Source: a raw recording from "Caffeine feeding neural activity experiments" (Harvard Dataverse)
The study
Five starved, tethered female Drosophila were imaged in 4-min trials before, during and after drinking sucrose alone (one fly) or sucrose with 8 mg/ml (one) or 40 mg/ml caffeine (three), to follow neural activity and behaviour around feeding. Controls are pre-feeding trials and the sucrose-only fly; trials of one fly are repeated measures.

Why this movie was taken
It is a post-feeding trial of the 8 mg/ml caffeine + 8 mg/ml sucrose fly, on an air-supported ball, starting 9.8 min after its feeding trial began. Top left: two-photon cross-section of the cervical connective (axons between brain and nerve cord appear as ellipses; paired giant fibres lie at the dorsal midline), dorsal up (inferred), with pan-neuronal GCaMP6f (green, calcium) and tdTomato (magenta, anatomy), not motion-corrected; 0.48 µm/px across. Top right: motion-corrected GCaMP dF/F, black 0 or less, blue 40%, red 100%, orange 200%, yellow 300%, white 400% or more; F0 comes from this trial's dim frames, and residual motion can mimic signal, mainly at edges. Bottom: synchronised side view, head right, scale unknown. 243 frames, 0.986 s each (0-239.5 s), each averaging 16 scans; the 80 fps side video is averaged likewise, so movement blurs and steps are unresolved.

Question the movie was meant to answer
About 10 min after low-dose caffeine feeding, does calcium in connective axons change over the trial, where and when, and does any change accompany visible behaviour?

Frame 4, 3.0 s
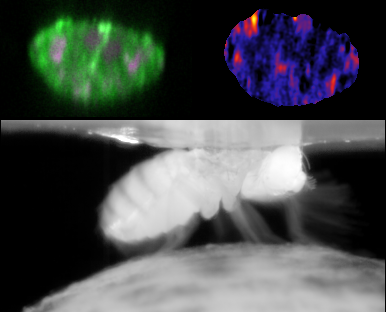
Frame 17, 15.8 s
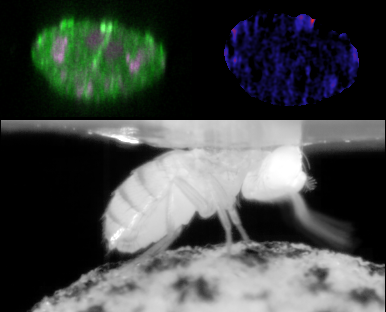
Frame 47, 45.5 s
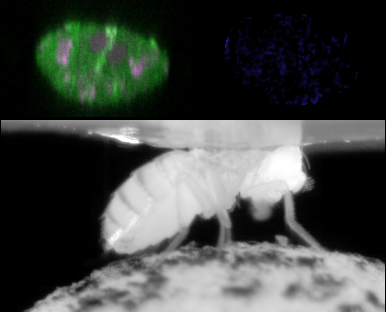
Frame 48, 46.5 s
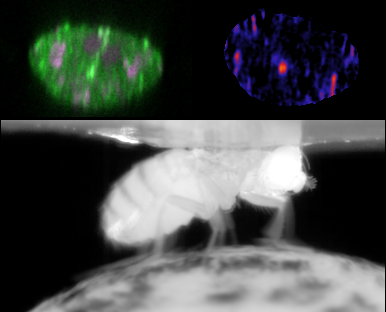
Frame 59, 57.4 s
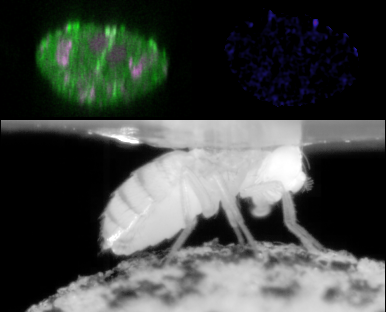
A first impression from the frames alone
Central axons follow a drive with retracted, bent forelegs more closely than ball motion or abdomen lift. Seen: the centre is strong when a foreleg is bent or drawn back under the head: 12.9, 46.5, 78.2, 180.1, 192.0, 213.8, 218.7, 232.6 and 239.5 s. It also reaches about 115% at 157.4 s, when the ball barely blurs but a foreleg is pulled back. It is weaker when the ball blurs strongly while the forelegs reach ahead: about 80% at 191.0 s against about 130% at 192.0 s, and about 70% at 221.7-222.7 s. Abdomen lift is a poorer match, because the abdomen is curled down with its tip near the ball at 12.9 and 239.5 s. Inference: these axons may carry a command or leg feedback for one kind of stepping, perhaps backward walking, pushing or struggling, rather than locomotion in general. Slow GCaMP decay explains some mismatches, such as 47.5 s, and walking direction is not resolved here.

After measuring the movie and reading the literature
Central nerve-cable spot brightens in whole-body movement bouts
In one 4-minute recording of one tethered fly, a spot in the middle of the nerve cable between brain and body brightened when the fly moved its middle and hind legs and abdomen along with its forelegs, and front-leg posture alone was a weaker match over the whole recording.

Tests the claim needs but that could not be run come first: leg-joint tracking, full-rate calcium deconvolution, ball direction from the 80 fps video, and this fly's pre-feeding trials. Everything below is one trial of one fly.

A small spot near the middle of the neck connective brightens repeatedly. It is mainly calcium: after registration, green there roughly doubles in strong frames (n=34 versus 107 weak) while tdTomato rises 4-7%, although red keeps some correlation and the tissue shifts during bouts.

The first reader proposed that it follows a bent, drawn-back foreleg better than ball motion or abdomen lift. Half holds. In 60 fast-ball frames ball blur does not predict it (r 0.09) and foreleg retraction does (0.64); in 18 of those 60 the spot is weak, though never below 16%. Over all 243 frames, foreleg retraction is the weakest main predictor (0.60, against ball blur 0.80, abdomen displacement 0.86, mid/hind-leg blur 0.90). Mid/hind legs and abdomen together reach a cross-validated R2 of 0.85; ball and foreleg raise this to 0.87, and the foreleg keeps a partial r of 0.32. Against my ranking, mid legs and abdomen do not significantly beat the foreleg in fast-ball frames, and raw foreleg-region pixels predict as well as mid/hind pixels. My abdomen measure mixes lift and curl.

Ball direction was partly recovered by texture matching. As the spot brightens, the surface moves posteriorly in 27 of 28 trackable steps (32 in all); as it fades, anteriorly in only 17 of 32, posteriorly in 5. A 2-D check is less clean (20 of 27 and 22 of 33). A circular-shift test gives p=0.004, and the ball edge drops in 28 of 32 rises. Averaging over 0.986 s, aliasing or the ball shifting in its holder could contribute. Published backward-walking neurons precede anterior rotation, so a backward-walking command is unlikely.

Inferred, not shown: the axons are active in vigorous all-leg stepping or pushing. The nearest paper opened, Chen et al. 2018, describes dorsal moonwalker ascending neurons firing as six legs push down on the ball; Chen et al. 2023 also reports pushing encoding. Cell identity, direction of signalling and cause are untested.

The matching paper reports walking-linked fluctuations of the whole connective. An equivalent strong focus appeared in 0 of 4 other movies, all of other flies. Nothing here speaks to caffeine. This is best filed as a probable new case of a known kind, with the foreleg emphasis corrected.

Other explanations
1. Foreleg-retraction command or feedback (the reader's), about 15% as main driver. For: partial r 0.32; 0.64 in fast-ball frames; foreleg-region pixels R2 0.80. Against: lowest of the main single predictors over the trial (0.60). Six frames with high foreleg measure and still mid/hind legs (25, 89, 144, 201, 202, 205) have 0-16% dF/F, but those viewed (89, 201, 202, 205) show proboscis or a leg held backward, so this is a weak counter-example.
2. Backward-walking command (MDN), about 5%. For: anterior rotation in 17 of 32 falls. Against: posterior in 27 of 28 trackable rises; published MDN activity precedes anterior rotation.
3. General locomotion or arousal with GCaMP decay, about 15%. For: ball blur r 0.80, frame-difference rank correlation 0.87, residual 16-49% in weak fast frames. Against: r 0.09 in fast frames; 0.5-1.5 s decay does not raise the ball fit above 0.81.
4. Residual motion or axon entering the plane, about 5%. For: shift r 0.73, red r 0.58. Against: red rises 4-7% while green roughly doubles; compact interior focus; a ventral focus follows forward forelegs instead (r 0.75, versus 0.20 with the centre).
5. Caffeine effect: not testable; no pre-feeding trial of this fly. The paper reports no large low-dose change.

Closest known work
Nearest: PMC6197219 (Chen 2018; opened passages). Same: connective cross-section on a ball; dMANs fire with rapid anterior-posterior ball rotations as all six legs push down; MDNs precede anterior rotation. Differs: sparse genetic label, no feeding. Left as new: only that a focus in a pan-neuronal recording shows a similar relation, with abdomen displacement as a strong correlate.
PMC10076225 (Chen 2023; opened passages). Same: ANs encode behavioural states rather than joint angles or single legs; MANs encode pushing and backward walking; 'foreleg ANs' are active in walking, pushing and grooming. Differs: identified lines, 3D pose.
PMC9605690 (Aymanns 2022; opened passages). Same: connective imaging; walking is the commonest DN encoding, dorsal connective. Differs: DN-only labelling; backward walking not analysed.
PMC9411199 (Hermans 2022; opened passages). Matching protocol; walking-linked fluctuations of the whole connective only.

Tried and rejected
Foreleg posture as best predictor: rejected over the trial; not distinguishable from mid legs or abdomen in fast-ball frames. Ball speed with GCaMP kinetics: does not rescue the fast-frame mismatch. Regional pixel models: foreleg 0.80, mid/hind 0.80, abdomen 0.79, ball 0.27, head 0.86; the head result is unexplained, as head position does not correlate (-0.05, -0.17), and thorax-top brightness (r 0.72) may be scattered light. Motion artefact: rejected as main cause. Abdomen edge positions are weaker (-0.61, -0.31, 0.44; their curl difference 0.81), so lift was not isolated. No duplicated frames.
Not run: null for the 3-D ball match (its 0.6 cut-off was arbitrary; the 2-D match used the 90th percentile of random pairs, 0.58). Frame averaging (0.986 s) hides steps, allows aliasing and could turn ball shifts or a leg overlapping the ball into apparent rotation; it smears the timing of calcium and behaviour. The single plane cannot separate adjacent axons. dF/F was read back from display colours, but raw green agrees (r 0.99).

